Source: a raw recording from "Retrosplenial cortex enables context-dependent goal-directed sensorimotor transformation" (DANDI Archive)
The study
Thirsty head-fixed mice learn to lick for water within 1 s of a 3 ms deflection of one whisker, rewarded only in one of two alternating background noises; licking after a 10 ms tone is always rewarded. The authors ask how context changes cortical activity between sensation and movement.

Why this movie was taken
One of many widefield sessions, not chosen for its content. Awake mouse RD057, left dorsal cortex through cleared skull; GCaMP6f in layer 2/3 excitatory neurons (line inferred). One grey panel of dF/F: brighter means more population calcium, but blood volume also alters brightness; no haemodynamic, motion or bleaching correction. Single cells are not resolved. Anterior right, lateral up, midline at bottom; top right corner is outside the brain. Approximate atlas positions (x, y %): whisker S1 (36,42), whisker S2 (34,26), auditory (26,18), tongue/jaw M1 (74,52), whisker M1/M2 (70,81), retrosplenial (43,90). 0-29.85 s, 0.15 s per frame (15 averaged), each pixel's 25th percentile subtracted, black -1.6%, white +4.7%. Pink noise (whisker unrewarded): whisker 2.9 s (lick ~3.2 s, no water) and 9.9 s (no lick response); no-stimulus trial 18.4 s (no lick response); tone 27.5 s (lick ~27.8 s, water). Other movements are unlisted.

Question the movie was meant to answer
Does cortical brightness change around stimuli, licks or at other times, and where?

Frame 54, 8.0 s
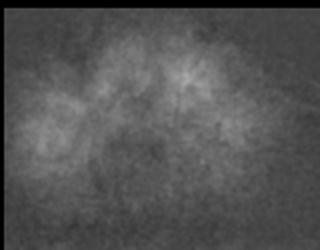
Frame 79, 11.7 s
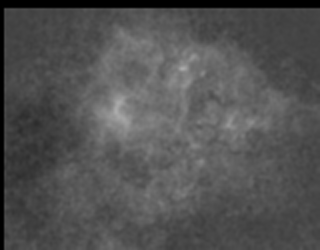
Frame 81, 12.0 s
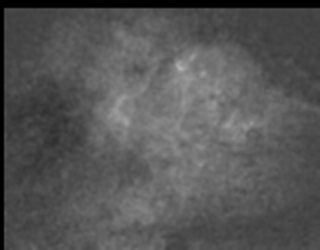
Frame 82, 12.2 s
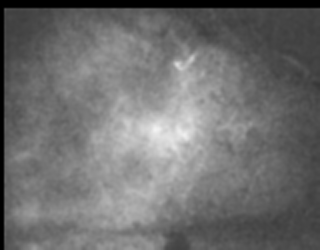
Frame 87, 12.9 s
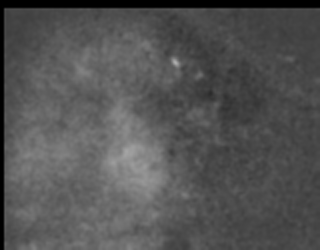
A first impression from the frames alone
A bright arc with a dim body-cortex centre follows two body bursts, perhaps as an opposed network state or a blood rebound. Seen: at 8.0 s and 16.1-16.6 s an arc brightens around relatively dim trunk/limb cortex. Both arcs come a few seconds after a body burst and its dimming (burst ending near 5.6 s; burst at 12.2 s). At 29.9 s posterior cortex is again modestly raised around a dark trunk/limb zone. Inference: three explanations compete. Orofacial and visual areas may become active as the body rests. Blood volume may undershoot after inflow, making tissue brighter than baseline. Arterioles around the former focus may constrict. The notes favour calcium because the patches are separate, but the timing after bursts leaves a vascular rebound open.

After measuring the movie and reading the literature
Passing bright cortical patches, probably not blood rebound
In a head-fixed mouse, separate patches of the brain's surface twice brightened at about the same moment around a dimmer body area a few seconds after bursts of activity there; this looks like nerve-cell activity more than blood flow, but whether the bursts set its timing remains unsettled.

Between bursts of body-cortex activity, separate areas of this mouse's dorsal cortex brighten around a dimmer trunk/limb zone. Two of three moments named by the first reader show it: four patches average 1.0-1.6% against 0.4-0.65% at 7.5-8.2 s, and 1.1-1.5% against about 0-0.6% at 15.9-16.6 s. Five choices of baseline all keep it, and there is no clipping or motion. At 29.9 s face cortex is below baseline, so there is no third arc.

The two events are not one pattern repeated. The round posterior patch, perhaps visual or parietal, is strong in the first and weak in the second (1.48% against 0.57%). It is loosely tied to the orofacial strip (r = 0.30), while face and tongue/jaw cortex move together (r = 0.91). Posterior cortex rises last in event 1 and only after the arc in event 2. The body zone is not suppressed in event 1; it is itself recovering.

The main tests needed are blood correction in the same animal and body video; neither could be run. Timing was testable but stays unresolved. Strict arcs followed 10 of 18 burst ends in four GCaMP clips from three mice. Shifting in time gives p = 0.006, but that null includes bursts, when an arc is impossible by definition. Against comparable quiet windows the result is 9 of 15, p = 0.115. Average arc brightness was not raised after bursts in any clip (p = 0.14-0.65). Darkening of the centre after a burst could itself favour the measure.

Blood is a weaker account of the bright patches. Inside cortex, local changes above 0.9% in 0.6 s fill 2.3-10.8% of quiet samples in four of four GCaMP clips and at most 0.05% in two of two GFP clips. Vessel contrast did not overshoot over the whole field. Contrary measurements: wS2, and tongue/jaw in event 2, change little faster than in GFP; field edges in GFP flicker strongly; upper-arc vessels were slightly bright in event 2 (0.32 against 0.26); and GFP mouse PB194 shows three arc-like frames after a burst. Residual inflow may deepen the dim centre of event 1.

I put ordinary spontaneous or small-movement calcium activity of known modules at about 60%, and a true post-burst state at about 15%. Which movement or state drives it is untested. Spontaneous mesoscale motifs are known in awake mice (PMC5328594); the passages I read of the source paper report quiet-window orofacial coupling but not this sequence. What is left as new is only the possible link to burst endings.

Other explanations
(a) Genuine preference for this arrangement after bursts (a structured post-movement state). For: 10 of 18 burst ends, p = 0.006 by shifts; main-movie arc-minus-centre p = 0.03 (two bursts). Against: matched quiet windows p = 0.115; arc brightness itself not raised after bursts (p = 0.14, 0.40, 0.65, 0.51); arc and centre correlate positively (0.42-0.66 here), so mutual opposition is not shown. About 15%.
(b) Residual inflow darkening the centre makes a wider activation look arc-shaped. For: centre -1.4% before event 1, vessel index still below rest; GFP PB194 has arc-like frames at 14.0-14.2 s about 2.5 s after a burst end; the arc-minus-centre measure favours times when the centre is dark, so it could also produce the timing link. Against: by 8.0 s the centre is at +0.5%; in event 2 it had recovered earlier. Main cause about 15%; contributor to event 1 about 50%.
(c) Blood undershoot/arteriole constriction brightening the arc. For: PB194 frames and small event 2 vessel rise in the arc zone. Against: no whole-field overshoot; local changes exceed interior GFP; the arc surrounds the old focus. About 8%.
(d) Motion, averaging, display or baseline artefact: hf energy flat, no clipping, five baselines agree. About 2%.

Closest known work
Nearest: PMC5328594 (opened, passages): awake and anaesthetised mice show a rich set of spontaneous mesoscale GCaMP motifs, and spike-triggered maps give no clear regional map with GFP. Same: spontaneous multi-area patterns. Different: spike-triggered, no aftermath of body bursts. Left as new: only a possible preference for an orofacial/posterior pattern after bursts, which is not established.
PMC5648115 (opened, passages): awake GCaMP6 corrected for haemoglobin shows focal motor, somatosensory and visual networks; strong anterior-posterior opposition mainly in anaesthesia.
PMC5883328 (opened, passages): running depolarises limb motor and auditory cortex and hyperpolarises barrel cortex and LM; voltage, not a post-burst arc.
PMC10120783 (opened, passages): post-stop cortical activation, M2 raised after spontaneous stopping; no such arc in passages read.
PMC12119086 (opened, passages): locomotion and stimuli change GFP brightness in widefield; supports vascular caution.
PMC13313688 (source, opened, passages): quiet-window orofacial coupling.

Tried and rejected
Event 1 template correlation: >0.6 in many frames of the same mouse's other session, some in RD056 and two in GFP PB194, so not diagnostic. Loose arc-minus-centre threshold: also crossed in PB194. Patch-scale spatial variance in quiet frames overlaps GFP (0.102, 0.113 against 0.110-0.202). Whole-field 0.6 s steps including edges: GFP PB194 not separated; interior restriction separates, a choice made after seeing the edge result. Delayed-response basis for the centre burst: undecided. Average arc brightness alone after bursts: no effect; strict-arc occurrence: split result depending on the null.

